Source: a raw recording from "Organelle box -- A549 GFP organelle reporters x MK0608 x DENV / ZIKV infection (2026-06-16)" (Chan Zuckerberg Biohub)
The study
Live human A549 lung adenocarcinoma cells carrying a GFP organelle marker and an mCherry virus reporter are filmed with or without dengue or Zika virus, and with MK-0608 (an inhibitor of viral genome replication) or its solvent DMSO. The collection allows organelles and reporter to be compared across these conditions.

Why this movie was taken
It is one field of the uninfected, DMSO-only control, one of 9 fields from this well; fields may overlap and are not independent replicates. Top left: GFP-G3BP1, a stress granule marker, as a maximum projection that may not span the cells' whole depth. Top right: label-free phase, one plane. Bottom left: mCherry pAL40, a dengue infection sensor; from general knowledge, not the record, such sensors sit in the endoplasmic reticulum and enter the nucleus once cut by the viral protease. Bottom right: merge, GFP green, mCherry magenta. Spinning-disk confocal, 0.353 µm per pixel. Only 4 frames, at 0, 6, 12 and 18 h after the first, so cells can move, divide or detach unseen. Contrast is fixed, gamma 0.7; bright parts can saturate. Bleaching, drift and focus are uncorrected.

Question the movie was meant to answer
Without virus or drug, how are G3BP1 and the sensor distributed, and do they or the cells change over 18 h?

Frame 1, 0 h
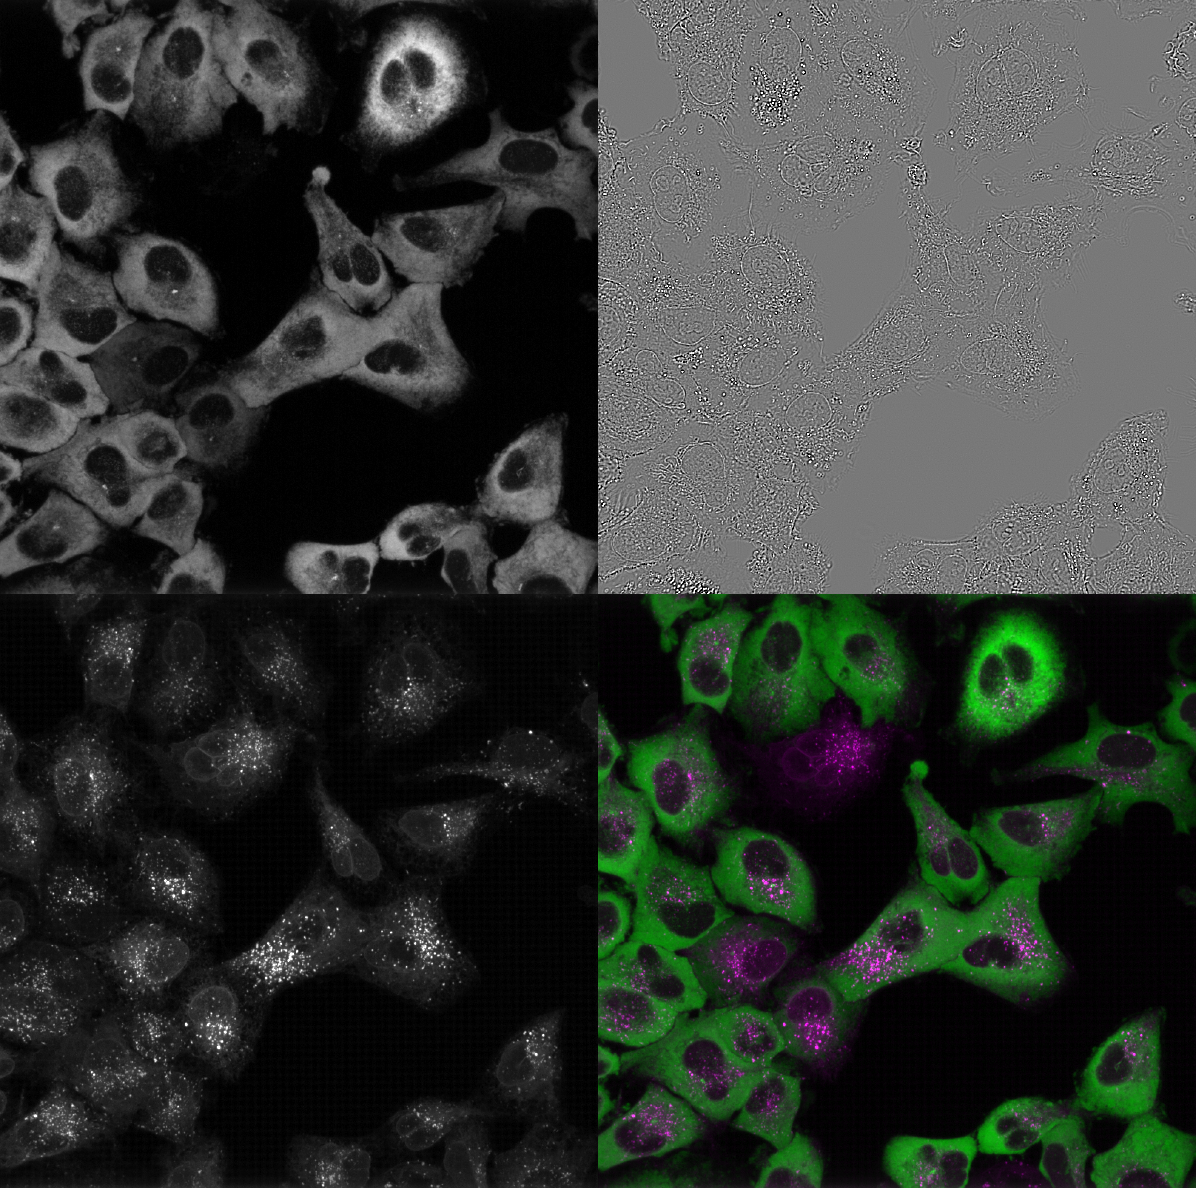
These A549 cells are unstressed and uninfected, and they set the baseline for how G3BP1 and the sensor look without virus. G3BP1 is an RNA-binding protein that normally stays dispersed in the cytoplasm. When stress stalls translation, it condenses with untranslated mRNA into stress granules, a response flaviviruses are known to limit [PMC6613768]. Here GFP-G3BP1 is spread smoothly through the cytoplasm and largely excluded from nuclei. Some cells hold one or two small bright foci near the nucleus, too sparse to look like a general stress response.

The sensor should sit in the ER until viral protease releases its mCherry to the nucleus. It shows a faint haze with nuclear outlines, and some nuclei carry weak signal even without virus, so low nuclear mCherry alone cannot indicate infection. Its brightest signal is in clustered puncta beside nuclei, probably lysosomes holding acid-resistant mCherry, though reporter aggregates or autofluorescence are possible.

Expression is uneven: two neighbouring cells have dim G3BP1, at less than half the typical level, and two sensor-bearing cells have almost none, one in the open with several nuclear outlines and one cut off by the lower edge of the field. The cells are flat and spread in patches, with about a fifth of the substrate bare, and several have paired or lobed nuclei. The later frames test whether this distribution holds as the cells move and grow.

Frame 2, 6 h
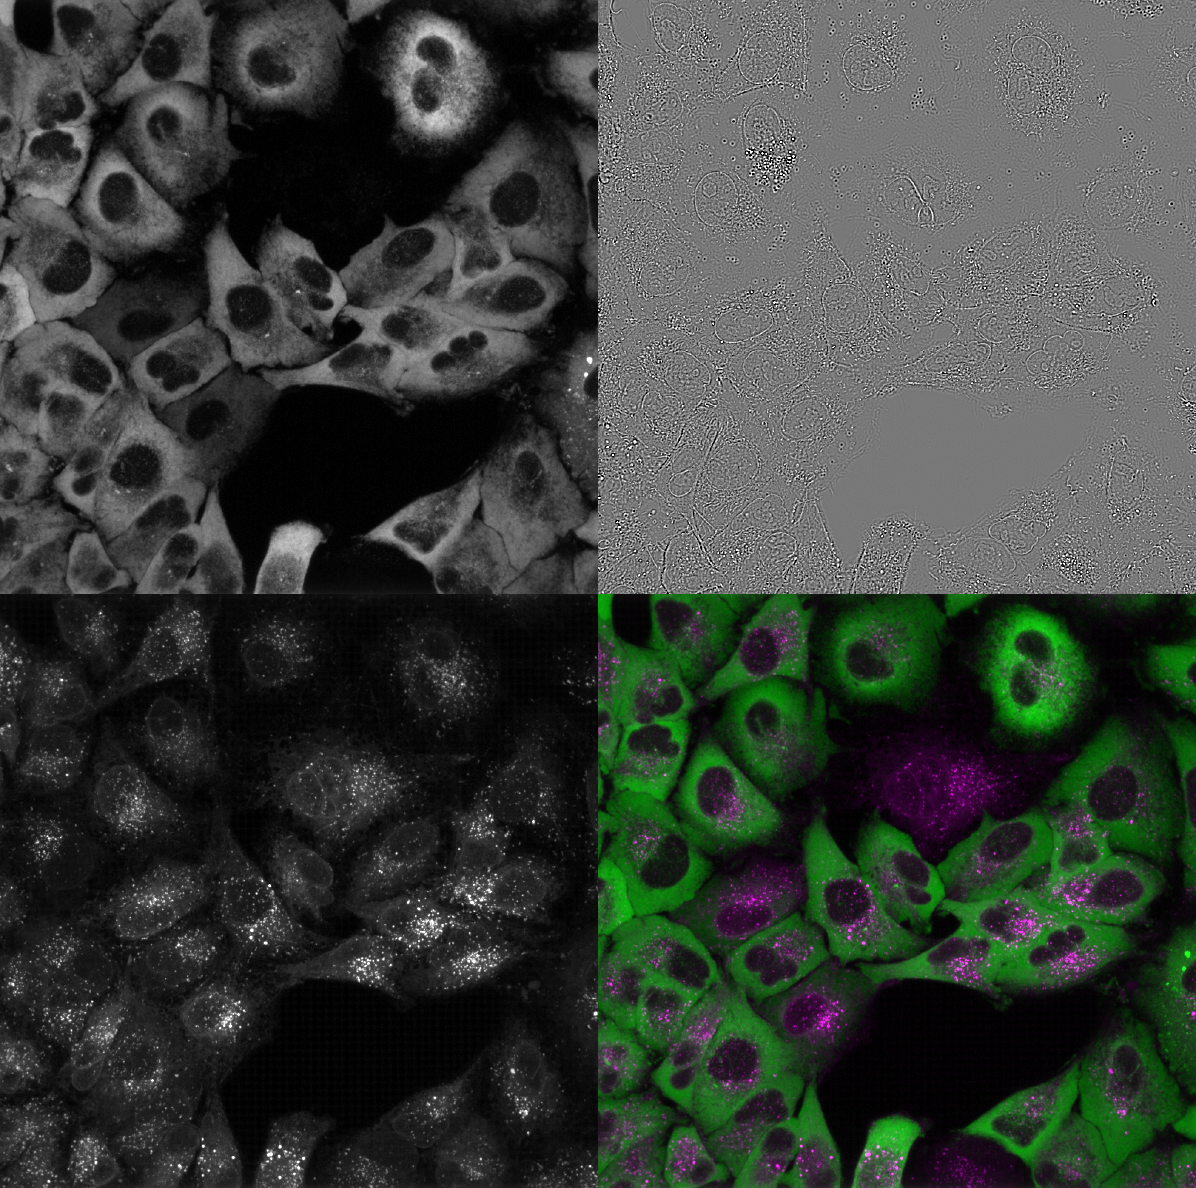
Over six hours the cells spread, rearrange and gain in number while both reporters keep their baseline distribution. Bare substrate falls from about a fifth of the field to under a tenth, and roughly 47 cells are present against 37 before. Migration, division or both could explain this, since no mitotic cell is caught and six hours could hide a whole division. Much of the space above the central patch is now covered by the sensor-bearing cell with almost no G3BP1, which has spread from about 4,500 to 7,000 µm², so the gap left in the G3BP1 channel there is largely occupied.

G3BP1 remains mostly dispersed in the cytoplasm and excluded from nuclei, so neither DMSO nor growing crowding has triggered widespread granule formation. The exception is a cell at the right edge with dozens of bright G3BP1 foci that carry no sensor signal, which argues against autofluorescence. The visible part of the cell is flat and attached, so it does not look like it is dying. Stress granules confined to this one cell, or aggregates of the reporter, are both possible.

The two G3BP1-dim cells stay dim although a brighter cell now sits between them, and the cell with almost none stays dark. These differences therefore probably reflect stable reporter expression rather than passing stress. The sensor's puncta still cluster beside nuclei, with no nuclear gain, as expected without viral protease.

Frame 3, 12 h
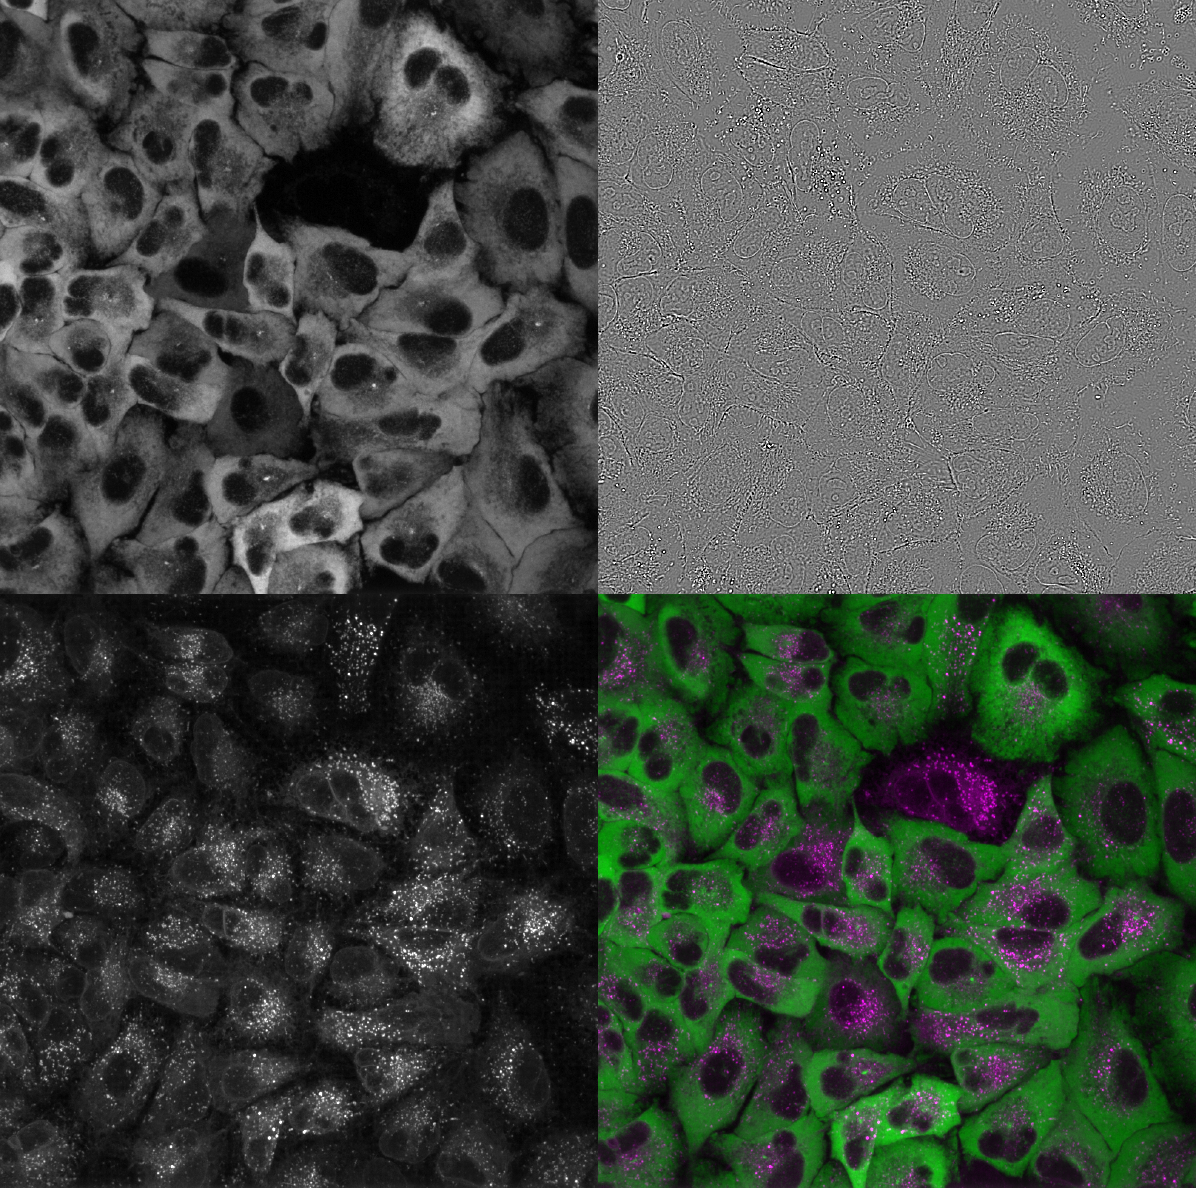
The cells have closed the sheet: the large gap below the central patch is now filled by cells that press edge to edge, and almost no bare substrate remains. The field holds roughly 58 cells, about a quarter more than at 6 h, so the gap was filled by added cells as well as by spreading. Division and inward migration could both supply them; no mitotic figure is caught here and six hours hides individual paths. Other control fields of this well also filled over the filming, and one caught a cell in metaphase at 6 h, so division is a likely contributor.

The remaining dark area in the G3BP1 channel is not empty. The sensor-bearing cell with almost no G3BP1 occupies it, now retracted to about 5,600 µm² among its encroaching neighbours. It still shows several nuclear outlines, as at 0 h. Its sensor puncta lie beside the nuclei as before but look larger and brighter. They were more tightly gathered at 0 h without being this bright, so packing alone does not explain it; the vesicles may be accumulating mCherry or have come better into focus.

Crowding has not provoked a stress granule response: G3BP1 remains dispersed and outside nuclei, with only isolated foci. At the right edge, a flat cell in the place of the multi-focus cell now has smooth G3BP1. If it is the same cell, its foci have dispersed, as reversible stress granules would, but the cut-off view leaves its identity open. Two dim cells, probably the same pair, persist despite rearrangement, favouring stable expression differences. Sensor puncta remain mostly outside nuclei, with no nuclear gain.

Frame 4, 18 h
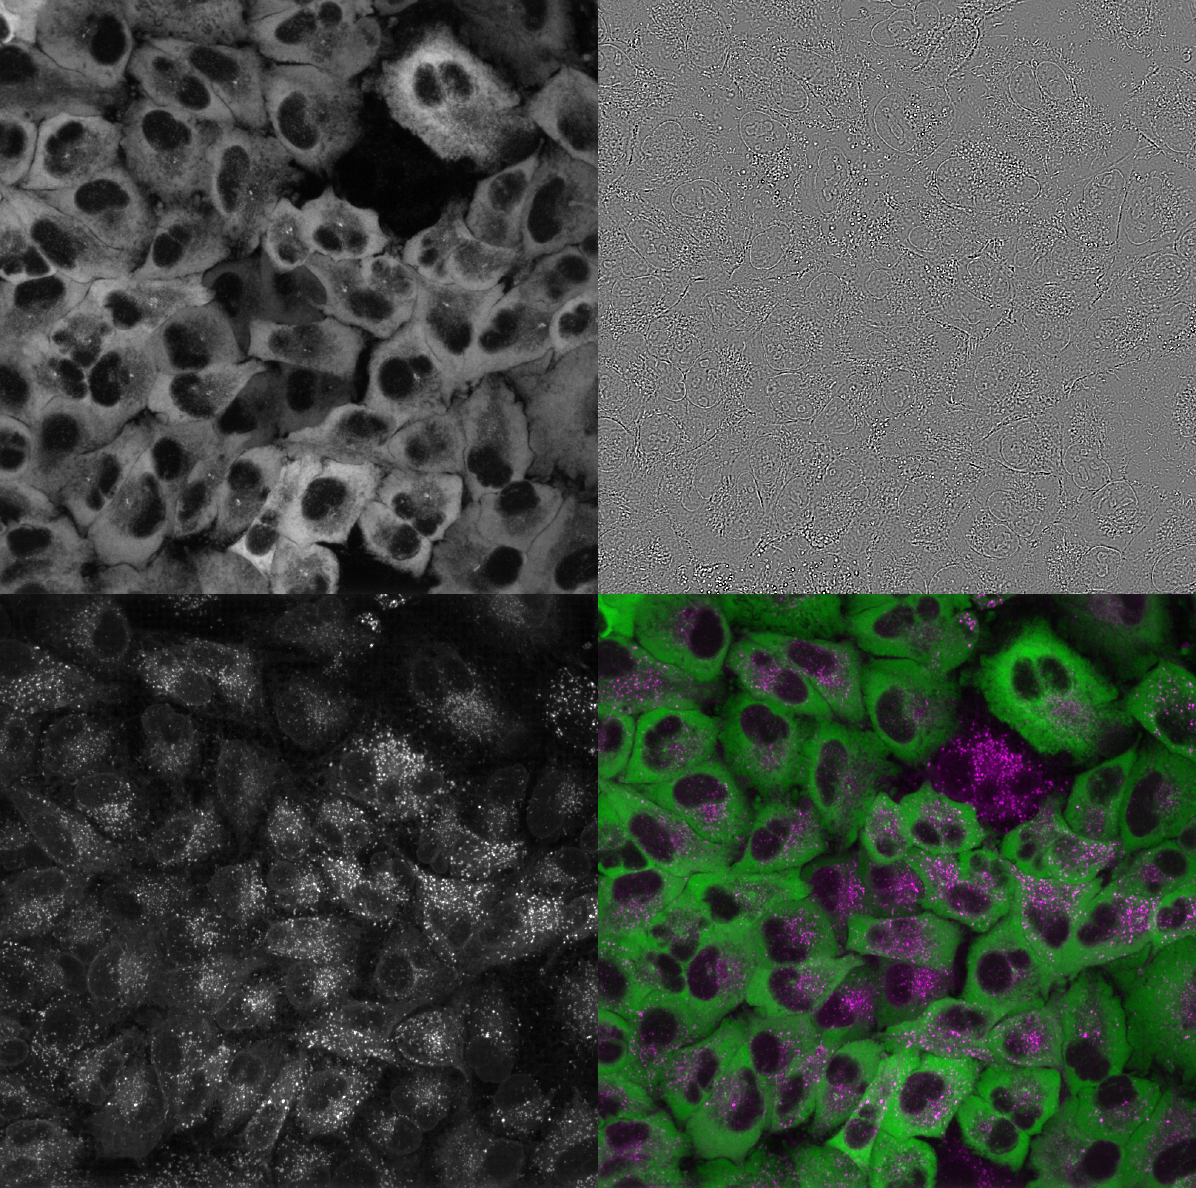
The population is probably proliferating as well as rearranging. The two cells with dim G3BP1 at 12 h have become two adjacent pairs, four dim cells in all, in the same part of the sheet and each with its own cluster of sensor puncta. The simplest reading is that each divided unseen and passed its low expression to both daughters, although dim cells migrating in remains possible. This strengthens the case for heritable reporter differences. The field now holds roughly 70 cells, and with no bare substrate left to spread into, the added cells pack more tightly.

The cell with almost no G3BP1 has shifted and is somewhat more compact among its neighbours, but keeps its many bright sensor puncta and more than one nuclear outline, so it shows no sign of having divided. A G3BP1-poor, sensor-bearing cell is again visible at the lower edge, where one has been cut off by the field since the start.

G3BP1 remains dispersed outside nuclei. Small perinuclear foci are about as numerous across the field as before although the cells have multiplied, so they are not becoming commoner and no stress granule response appears. Sensor puncta stay mostly outside nuclei with no nuclear gain. Across 18 h, these controls therefore change in arrangement and number, while both reporters hold their baseline distribution.

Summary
These uninfected A549 cells grow into a confluent sheet while both reporters keep their resting distribution. G3BP1 is an RNA-binding protein that condenses into stress granules when translation stalls. The sensor should stay in the ER until viral protease frees its mCherry to enter the nucleus. At 0 h the cells lie in loose patches, with G3BP1 dispersed in the cytoplasm and the sensor seen as a faint haze, nuclear outlines and bright perinuclear puncta. By 6 h the cells have spread and regrouped, by 12 h they have closed the last large gap, and at 18 h they are denser still. Rough counts rise steadily, from about 37 to 47, 58 and 70 cells. The population probably grew by division as well as migration: no mitosis was caught here, but other control fields of this well filled over the same period and one shows a metaphase cell. Two G3BP1-dim cells at 12 h become four at 18 h, as expected if each divided. Neither crowding nor DMSO produced a widespread stress granule response.

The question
The movie largely answers this for one field. All four frames show G3BP1 dispersed in the cytoplasm and largely excluded from nuclei, with isolated foci that do not increase although the cells nearly double. One edge cell at 6 h is the exception, with dozens of foci; a flat cell in its place at 12 h has smooth G3BP1, but may not be the same cell. The sensor is brightest in perinuclear puncta, though these hold only about a fifth of its signal and the rest is diffuse haze. Its nuclear level stays at about 0.7 to 0.85 of the surrounding cytoplasm throughout. In one dengue-infected field of the same set, that ratio rises from about 1 to nearly 6 by 18 h, so the measure would have shown sensor release. The clearest change is in the cells: the gaps close between 0 and 12 h, and numbers keep rising to 18 h. Brief granules or divisions could fall between frames, bleaching and focus are uncorrected, and one field cannot represent the whole condition.

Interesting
First, low G3BP1 reporter expression seems to be inherited: two cells with less than half the typical level persist to 12 h and become two adjacent pairs by 18 h, all still carrying sensor puncta. This could reflect transgene silencing or a low-expressing clone. I am moderately confident; imaging every 10–15 minutes and regrowing sorted dim cells would test it.

Second, two large cells with more than one nuclear outline stay undivided while the sheet fills around them: a G3BP1-bright cell with two nuclei and the sensor-bearing cell with almost no G3BP1. They may be polyploid cells that have left the cycle after failed cytokinesis. The persistence is fairly secure, the arrest is a guess; DNA content, EdU and p21 staining would test it.

Third, the sensor's brightest signal lies in perinuclear puncta rather than the ER, and in the G3BP1-poor cell the puncta's summed signal more than doubles over 18 h, though a focus change could contribute. These may be lysosomes that retain mCherry after sensor turnover, since mCherry keeps fluorescing in lysosomes [PMC3931630], which would complicate whole-cell intensity readings. I am moderately confident; LAMP1 or LysoTracker labelling, bafilomycin and sensor-free cells could separate lysosomes from aggregates and autofluorescence.

